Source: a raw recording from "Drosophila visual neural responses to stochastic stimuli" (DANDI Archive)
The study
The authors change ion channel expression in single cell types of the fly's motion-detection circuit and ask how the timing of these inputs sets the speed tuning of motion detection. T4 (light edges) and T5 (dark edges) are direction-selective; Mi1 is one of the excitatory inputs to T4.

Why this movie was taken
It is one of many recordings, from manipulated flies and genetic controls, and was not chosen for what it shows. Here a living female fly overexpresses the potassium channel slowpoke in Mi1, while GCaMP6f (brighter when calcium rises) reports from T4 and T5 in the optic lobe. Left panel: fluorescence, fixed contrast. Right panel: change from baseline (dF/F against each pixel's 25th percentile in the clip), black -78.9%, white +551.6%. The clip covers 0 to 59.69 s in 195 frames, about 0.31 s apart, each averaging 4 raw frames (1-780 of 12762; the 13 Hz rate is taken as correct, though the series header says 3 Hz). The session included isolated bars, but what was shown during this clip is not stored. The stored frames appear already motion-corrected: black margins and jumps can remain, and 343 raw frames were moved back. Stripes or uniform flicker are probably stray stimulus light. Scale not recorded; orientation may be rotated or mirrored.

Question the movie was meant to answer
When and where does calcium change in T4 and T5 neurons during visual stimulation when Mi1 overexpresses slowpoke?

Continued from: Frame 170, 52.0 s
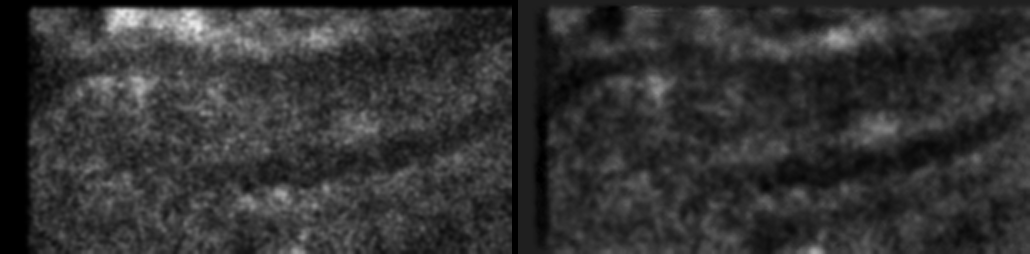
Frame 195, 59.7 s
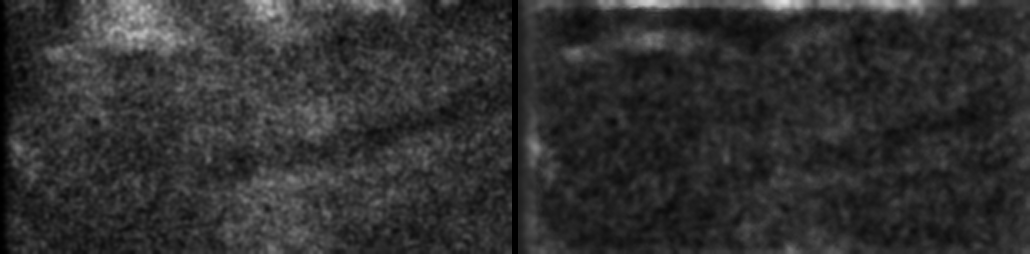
The T4/T5 arbors end the clip at rest: no layer activates, and brain movement accounts for most of what changes. At 57.2 s the tissue returns to nearly the same sideways position as at 52.0 s, and the same pattern reappears: upper and middle bands above baseline, dark strips below it, and a curved rim with a compact, tapering spot at the neuropil's near end. That repeat supports displacement as the cause of the 52.0 s brightening. The rim and spot are probably standing neurites, seen less clearly at 54.5 s and lost at 58.5 s, when the view probably also changed depth.

At 54.5 s, dF/F is close to baseline across the layers. The diffuse patch deep to the lower band at 59.7 s barely rises in dF/F, so it is probably resting fluorescence. Several other flies in this study begin to brighten again at about 58 s, so a stimulus may have returned; these columns have not answered it by the end, perhaps because it had yet to reach their part of the view. The four waves remain the best evidence of responses; whether slowpoke in Mi1 altered them needs stimulus times and matched controls.

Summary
T4 and T5 neurons detect motion direction by comparing signals from neighbouring points in visual space; Mi1 supplies T4 with fast excitation. Their GCaMP6f-labelled arbors mostly stayed near resting calcium, broken by four calcium waves along the lower band. Two ran from the near to the far end (11.4-13.5 s, probably entering at 10.8 s, and 24.0-25.8 s), in the deeper part of the band. Two ran from far to near (33.8-35.7 s and 46.2-47.7 s), just beneath the dark strip, at about half the distance from it. Columns lit in turn and dimmed behind the front, each run taking about 2 s. Local responses followed at 15.4-18 s, 36.6-38.5 s and 49.2-50.5 s, and small spots flared at 20.3 s. Five other flies of the study, manipulated and control, brighten at nearly the same times as the waves, so moving bars or edges probably drove them. Movement sideways and in depth explains many other changes, including the compact body at 26.8 s and much of the upper-margin brightness at 14.2 and 59.7 s.

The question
Partly. Calcium rose most convincingly in the lower band during the four waves, with the clearest front at 33.8-35.7 s: the 34.8 s view shows intense clusters toward the near end and a fading tail behind. The arbors were quiet at 0-9 s, 40-44 s and 52-60 s. That these are visual responses is inferred from their order, repetition and shared timing across flies, because stimulus times are missing. T4 and T5 cannot be separated, nor can the layers be named. Control flies respond at similar times, but they were imaged in different tissue planes and also moved, so nothing here shows whether slowpoke in Mi1 changed response size, timing or speed tuning.

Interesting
1. Opposite waves used two adjacent sheets of the band, each direction twice. This fits neighbouring lobula plate layers tuned to opposite directions, as known for T4/T5 axons [PMC6361130]; changes in focal depth could exaggerate the offset. The directions are fairly certain, the layer identity is not. Test: identify the layers anatomically, label T4 and T5 separately, and present bars in known directions.

2. A patch across the dark strip peaked with the third wave at 35.4 s and brightened again with the fourth at 47.4-47.7 s. It could be dendrites and axon terminals of the same columns, or another subtype viewing the same point. Confidence is moderate to low, because it also flared at 20.6 and 45.8 s, and depth movement could expose it. Test: correlate the two sites over repeated stimuli, using volumetric imaging and a calcium-insensitive red marker.

3. A far cluster with deep spots lit up without a sweep after the first wave (15.4 s) and again after the third (36.6 s). Some other flies show a second response at about 14-16 s and 36-38 s, so a later stimulus in another direction or of another contrast is likelier than spontaneous activity. Confidence is moderate to low, because the brain moved at both onsets. Test: align these events to stimulus times in slowpoke and control flies, with motion tracked.

